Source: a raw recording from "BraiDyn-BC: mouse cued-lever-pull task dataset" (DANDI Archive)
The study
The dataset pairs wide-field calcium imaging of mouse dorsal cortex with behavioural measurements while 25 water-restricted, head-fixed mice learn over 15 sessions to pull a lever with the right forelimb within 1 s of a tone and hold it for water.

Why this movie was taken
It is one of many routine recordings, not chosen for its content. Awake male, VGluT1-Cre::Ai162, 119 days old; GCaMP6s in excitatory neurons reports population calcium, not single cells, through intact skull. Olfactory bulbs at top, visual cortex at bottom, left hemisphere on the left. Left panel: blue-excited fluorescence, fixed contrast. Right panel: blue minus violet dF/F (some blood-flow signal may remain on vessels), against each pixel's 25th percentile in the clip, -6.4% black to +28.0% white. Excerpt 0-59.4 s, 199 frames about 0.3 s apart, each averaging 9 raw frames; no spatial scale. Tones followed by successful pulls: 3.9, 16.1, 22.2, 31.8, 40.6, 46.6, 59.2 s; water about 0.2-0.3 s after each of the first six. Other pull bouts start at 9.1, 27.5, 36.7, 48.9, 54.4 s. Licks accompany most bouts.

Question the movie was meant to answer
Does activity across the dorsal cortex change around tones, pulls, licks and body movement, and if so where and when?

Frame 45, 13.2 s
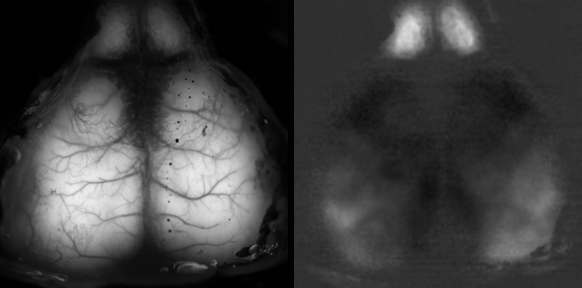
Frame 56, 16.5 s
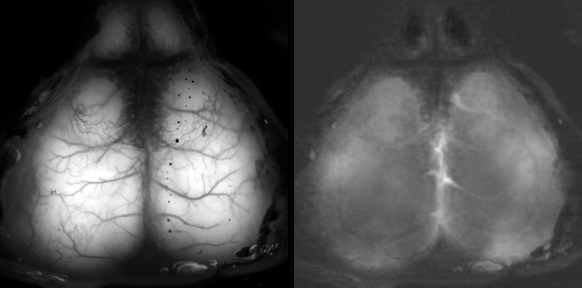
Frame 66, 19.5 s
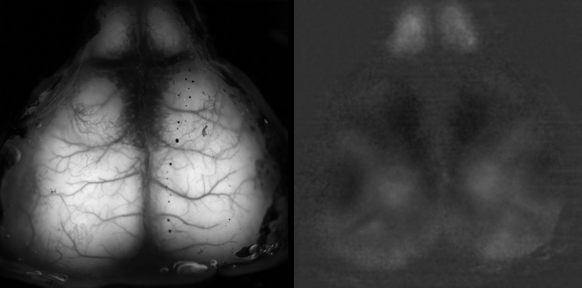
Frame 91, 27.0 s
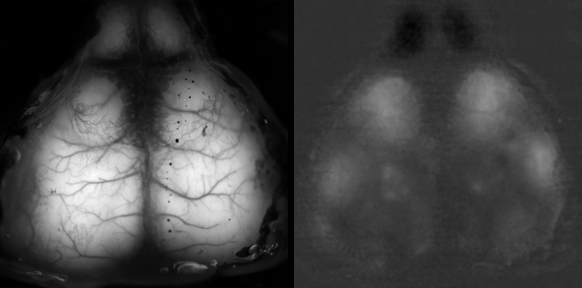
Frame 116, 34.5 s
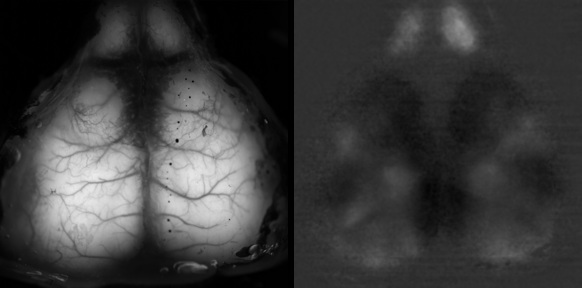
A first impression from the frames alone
Small, repeatable hot spots inside the probable hindlimb/trunk focus. Seen: at 25.2 s, as cortex goes quiet, the left posteromedial focus breaks into about three small spots around a dimmer centre, with one main small spot on the right. At 27.0 s, in the build-up to the untoned 27.5 s pull, spots appear at the same places on both sides, although frontal cortex is now active and was low before. In other frames (44.1, 49.2, 54.3 s) the left focus also looks lobed or ring-like. The notes treat this focus as one unit. Inference: weak drive may reveal separate excitatory subdomains (different hindlimb or trunk parts, or granular clusters) that merge when drive is strong. Vessel shadows, bone texture or a few very bright cell clusters are alternatives, and skull scatter limits what can be resolved.

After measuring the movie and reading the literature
Tiny touch-cortex spots stay lit after a pull
In one of 12 quiet moments in a one-minute recording of one mouse, four tiny spots in the probable leg-and-trunk touch cortex stayed lit on both sides for about three seconds after a lever pull, and one left-right pair of these places also fluctuated together in all three recordings of that mouse.

The repeat that the first reader saw is not one. Spots at 25.2 s and 27.0 s belong to one continuous episode, and the set of four appears in only 1 of 12 low-activity epochs and after 1 of 11 bout ends. Weak drive therefore does not explain it. The sustained state was not found in two other movies of this mouse or three of other mice.

The episode itself is clear. After the pull ending at 23.8 s, the probable hindlimb and trunk field fell silent, but three small places on the left and one on the right stayed 1-2 % brighter than their surroundings until the next pull at 27.5 s. Six consecutive frames have all four raised; 210 shifted copies of the geometry never exceed two. The spots are visible in uncorrected blue fluorescence, with little implied violet counterpart, and image motion was at most 0.06 px. The percentile baseline is constant in time and cannot make them; the excerpt cannot say how common they are. Three of the four strengthened after the movement, so they are not simply its tail. The upper left spot did decline from a movement peak. The medial left spot is the weakest, no brighter on average than its best frame elsewhere.

The strongest result is the pair formed by the medial left and right spots. With the episode removed, their fine-scale signals correlate at 0.86, 0.79 and 0.83 in 3 of 3 movies of this mouse (days 10, 4, 12), against circular-shift maxima of 0.28-0.38. In every movie the best-coupled of 710 left-domain pixels lies within one pixel of the medial left spot. Against a wider claim, the other two left spots have no consistent partner, mirror coupling of 0.7-0.8 is common across cortex, and the pair's coupling is lower in blue alone, with 0.38 in the implied violet. It was not measured in other mice.

Seen: one sustained four-spot episode and one stable bilateral pair, in one mouse. Untested: body part, cause and cells. Sustained responses to a held forelimb are known in mouse S1 (PMC10097678), so held posture is plausible, but no hindlimb view or touch map exists here. The passages read in the source paper do not report these spots.

Next: find every sustained episode of the pair in full-rate sessions of all 25 mice, check the real violet channel, and map the sites by touch and passive hindlimb and trunk displacement.

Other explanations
1. Vessel or bone mask over one uniform focus, about 10%. For: a vessel runs between LU and the lower spots, and R lies beside one. Against: away from vessels the pattern hardly follows raw brightness (r 0.01 left, 0.13 right); a fixed mask should act in all 12 quiet epochs, not 1.
2. Residual blood flow, about 8%. For: coupling 0.68 in blue alone, 0.38 in implied violet. Against: the episode is as strong in blue alone for LD, LM and R, and implied violet is small with mixed sign.
3. Slow GCaMP6s decay after the pull, about 15% as the whole story. For: LU declines from a movement peak. Against: LD, LM and R rise after it; 10 other bout ends leave no such set.
4. First reader's version, weak drive revealing subdomains that merge when drive is strong. Not supported: 11 of 12 low epochs lack the set. Separate sites exist; drive level does not explain when they show.
5. GCaMP-line epileptiform events, about 2%: those are large and brief; this is small and lasts seconds.
6. A few very bright cells, about 8%: cannot be excluded through skull; the LM-R pairing argues against it for those two only.

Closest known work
Nearest, opened in passages: PMC10097678, mouse forelimb S1. Same: two-photon imaging found occasional sustained responses while the limb is held. Differs: forelimb, single cells, imposed displacement. Left as new: a spontaneous sustained multi-spot state in the probable hindlimb/trunk field, and one bilateral site pair stable over days.
PMC3400596, opened in passages, anaesthetised rat: ipsilateral paw stimulation starts two foci. Same: more than one focus. Differs: milliseconds, foci in motor and somatosensory cortex, no subdomains.
PMC5604087, opened in passages: epileptiform GCaMP6 events, nearly always bilateral; large and brief, unlike this.
PMC5328594, not opened, opening of abstract only: mesoscale motifs in spontaneous activity; a lead only.

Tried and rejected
- Whole template in other same-mouse movies: maximum r 0.48 and 0.42, mostly a domain-shaped match.
- Ring shape in band-passed maps: partly expected from filtering a flat disc, not counted.
- Compact seed maps: no evidence, random seeds have similar footprints.
- General persistent-spot detector: 20-65 places per movie, mostly in strong activity, not specific.
- Load-sensor correlation: weak, unspecific.
- LM-R as the only strongly coupled site in cortex: rejected.
- LU and LD as stable bilateral sites: rejected.

